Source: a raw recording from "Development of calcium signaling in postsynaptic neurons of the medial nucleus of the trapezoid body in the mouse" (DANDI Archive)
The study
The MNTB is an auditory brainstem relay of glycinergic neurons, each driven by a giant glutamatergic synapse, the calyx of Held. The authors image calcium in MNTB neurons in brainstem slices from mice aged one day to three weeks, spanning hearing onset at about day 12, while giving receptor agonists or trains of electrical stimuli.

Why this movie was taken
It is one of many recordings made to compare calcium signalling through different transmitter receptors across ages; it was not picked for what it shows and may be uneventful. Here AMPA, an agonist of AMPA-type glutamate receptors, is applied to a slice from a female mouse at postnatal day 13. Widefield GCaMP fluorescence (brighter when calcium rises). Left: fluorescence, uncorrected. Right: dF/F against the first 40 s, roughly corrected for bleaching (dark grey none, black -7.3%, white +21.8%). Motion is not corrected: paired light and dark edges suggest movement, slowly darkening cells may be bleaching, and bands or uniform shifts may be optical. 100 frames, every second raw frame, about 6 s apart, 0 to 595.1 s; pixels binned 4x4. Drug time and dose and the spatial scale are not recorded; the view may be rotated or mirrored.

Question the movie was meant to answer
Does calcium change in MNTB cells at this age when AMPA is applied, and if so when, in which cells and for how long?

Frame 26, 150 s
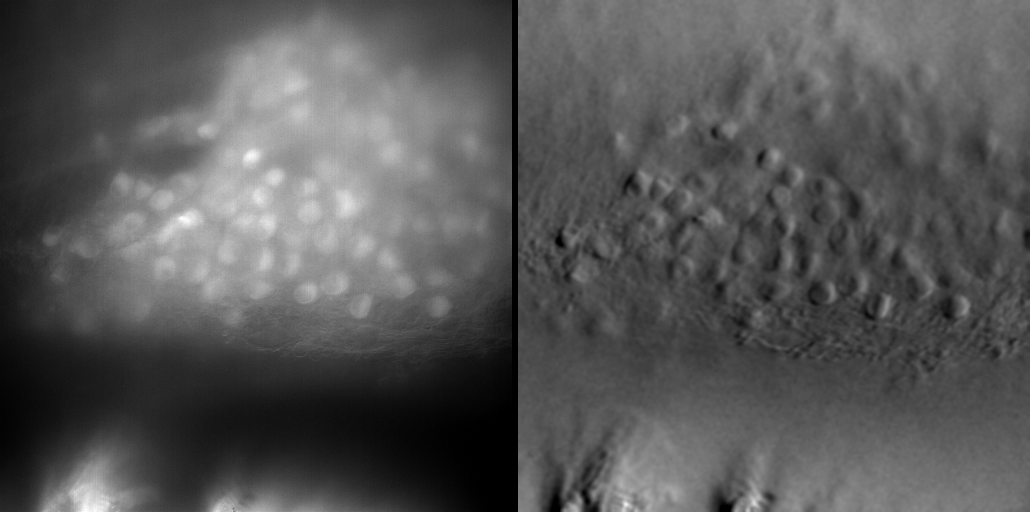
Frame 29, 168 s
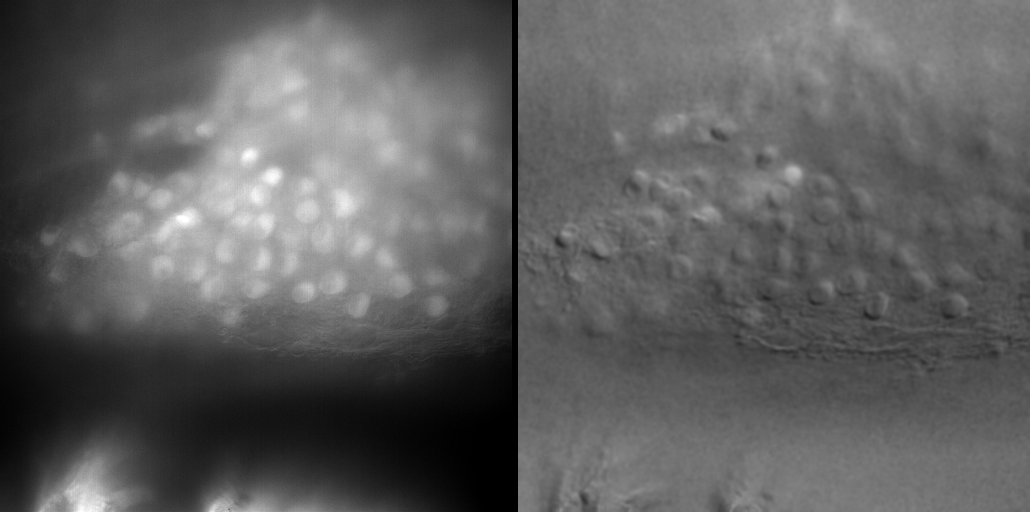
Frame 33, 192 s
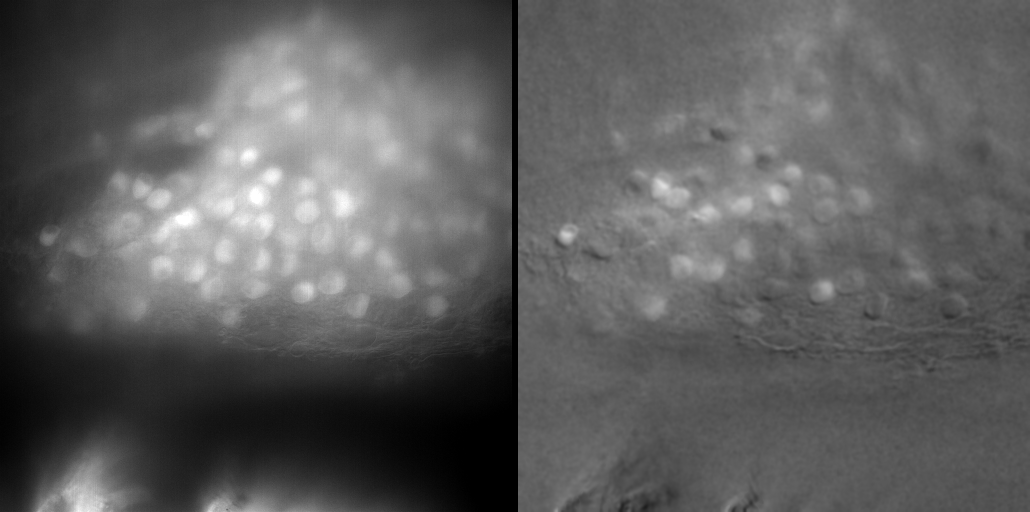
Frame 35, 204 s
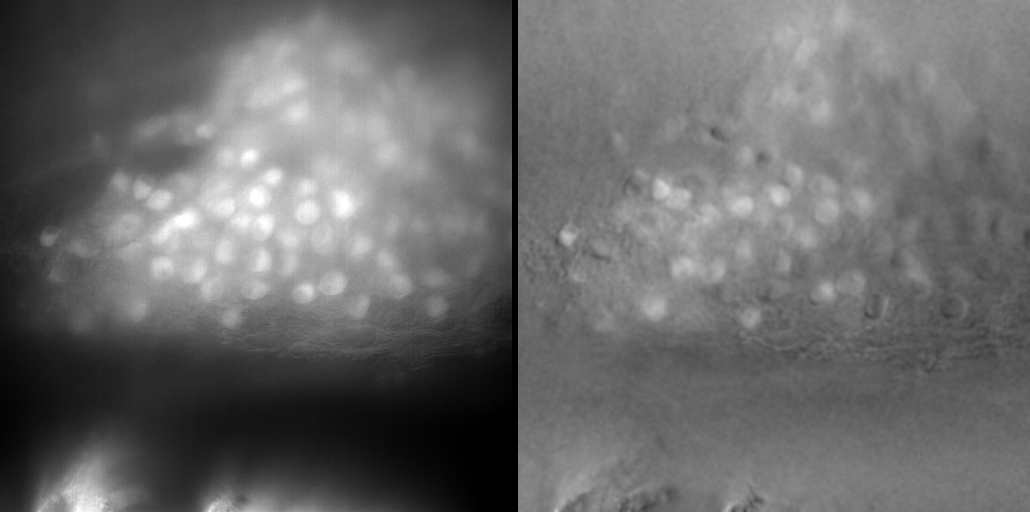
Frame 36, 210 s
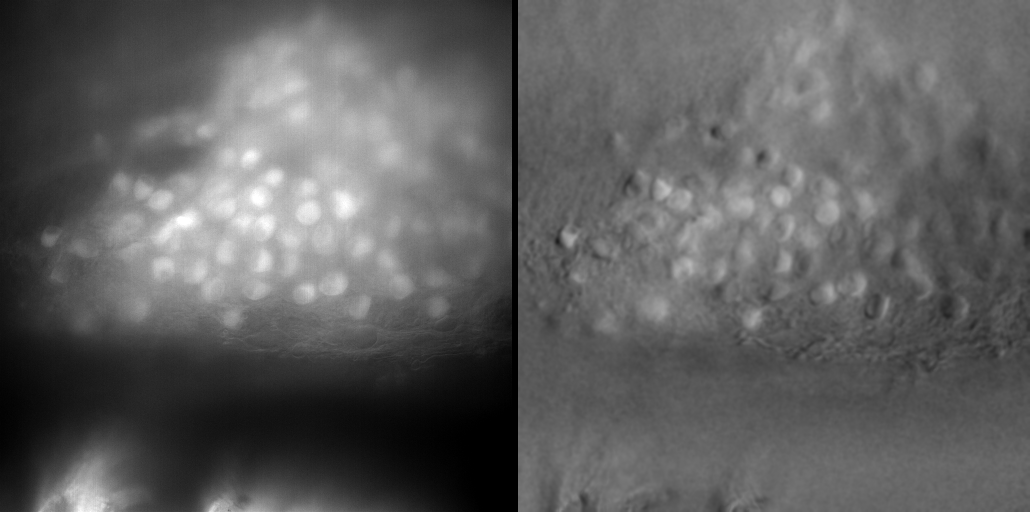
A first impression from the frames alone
Responding and silent neurons occupy separate zones with a fairly abrupt boundary. Somata at the tapered end and in the centre fill with signal at 186-204 s. Those toward the opposite side stay flat or show only rims, including a sharply focused soma beside the fibres only a short distance from filled neighbours. Focus alone does not explain this. A smooth drug gradient would be expected to give graded amplitudes and delays, whereas a step between neighbours suggests cell-intrinsic differences. Established knowledge: the MNTB is tonotopic with graded potassium conductances. Inference: the boundary could reflect tonotopic differences in excitability or calcium-channel recruitment around hearing onset, but perfusion, cell health or indicator level could also produce it.

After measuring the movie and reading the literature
AMPA calcium responses missing toward one side
When an AMPA-receptor drug reached this slice of young mouse auditory brainstem, 18 of 35 measured neurons over most of the field brightened promptly (31 of 35 if later, less certain rises are counted), against 0 of 13 on the far side (3 of 13 with later rises), and neither the sharpness of the edge nor its cause could be established.

Three things the first reading needs could not be tested: whether the flat cells are healthy (high potassium), whether the pattern follows bath flow (reversed flow), and which way the tonotopic axis runs. The pattern is one slice of one animal, and a significant two-zone split was found in 0 of 3 other AMPA movies with responses, though the P14 movie leaned the same way (21/48 v 0/11, p=0.11).

What is seen: AMPA raises calcium from about 165 s, peaking near 200 s. After motion correction and subtraction of each cell's surround, 18 of 35 somata over the tapered end and centre responded promptly, against 0 of 13 toward the opposite side. The cut came from the data, but a permutation repeating that choice gives p=0.009. Focus and dimness do not fully explain it: contrast-matched cells differ, and an average response injected into the far cells was recovered in 12 of 13. Half-size responses would be found in only 8 of 13, so weak ones remain possible there.

The zones are not uniform. Seventeen of 35 cells on the responding side were not prompt, 16 of them within 34 px of a prompt one. Most rose later; counting late rises gives 31/35 against 3/13, which supports the reader's division. Late rises are less secure, because sharpness also rose over the fibres.

The border is not shown to be abrupt. A step does fit better than a straight line, against my reading. But widths from 1 to 50 px fit about equally, the border's position is poorly fixed, cells just past it carry small signals, and the haze fades progressively.

Could the recording produce it? Binning, widefield haze and skipping alternate frames could blur or hide small responses, and surround subtraction lowers cells near bright neighbours. Some adjacent cells still differ threefold without it. It is unlikely to create 0/13 alone.

The cause is inferred. I favour uneven responses to a bath-applied drug with a fade toward one edge, about 50%. Stronger prompt responders are earlier. Sideways wash-in is weakened but not excluded: onset did not follow position in 18 prompt cells, yet automatic regions gave a peak-time trend along y. Plain delay fails for far cells, flat to 366 s. Step fits were also significant in movies with 1 responder, a caution.

The nearest paper is the source itself. It averages 8-12 chosen cells, tabulates 11 responding alike, and says tonotopy was not accounted for. MNTB gradients in sodium current and soma size are known. What remains new is one slice's uneven count. Interest is low.

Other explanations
1. Lateral wash-in along bath flow, about 15%. For: one-sided fading; with automatic ROIs peak time follows y (rho 0.40, p=0.007, 45 responders). Against: in 18 prompt cells latency does not track x (p=0.40) or y (p=0.14), plane R2 0.16, and in 35 cells with late ones not x (p=0.95); far cells stay flat. Reversed flow not available.
2. Damaged or insensitive cells on the right, about 15%. For: sharply outlined flat cells (3, 8). Against: ordinary baseline contrast. High potassium not available.
3. Tonotopic difference in excitability, calcium-channel recruitment or receptor type, about 10%. For: mediolateral MNTB gradients known. Against: orientation unknown; no significant split in 3 other movies; authors saw spikes in 0/4 P14 cells in AMPA, which weakens a spike-threshold version only.
4. Focus, haze, illumination or processing alone, about 10%. For: right side dimmer (brightness v amplitude rho 0.34); sharpness rises on left and fibres but not right; widefield haze and annulus subtraction can hide or reduce responses. Against: x effect survives controlling for brightness (partial p=0.02), 8/14 v 0/5 at contrast >250, injected full responses recovered.

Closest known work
Nearest, PMC13679670, opened: same experiment, the data set's own paper; averaged AMPA responses with similar percent change in 11 tabulated cells. Left as new: only that in one P13 slice prompt responses were 18/35 v 0/13 by position.
PMC13314488, opened in passages: medial-lateral sodium-current differences in MNTB, potassium-channel gradients cited; no agonist calcium imaging in those passages.
PMC5304411, opened in passages: medial-lateral soma size gradient; no agonist calcium imaging in those passages.
PMC12839610, opened in passages: early and late responders to an AMPA/kainate agonist in hippocampus; no spatial boundary in those passages.
PMC4045546, opened in passages: slow, depth-dependent drug equilibration in slices; a mechanism only.

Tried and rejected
Display gamma could not be fixed; amplitudes may be off by some 20-30%. Step, line and sigmoid fits did not settle sharpness. Step fits were also significant with 1 responder each in DHPG (p<0.0025) and P21 AMPA (p=0.048), so the step test alone does not prove a calcium zone. Broad automatic detection gave clustering in the main movie (Moran 0.55), 246 (0.37) and 263 (0.21), against a purely patchy reading; it includes off-nucleus points, so it was not relied on. The automatic pipeline also gave negative 'responses' in 9 cells of 263, 5 of DHPG and 1 of 246, an error rate to bear in mind. Moran was not rerun without annulus subtraction. Frames after 366 s were not traced.

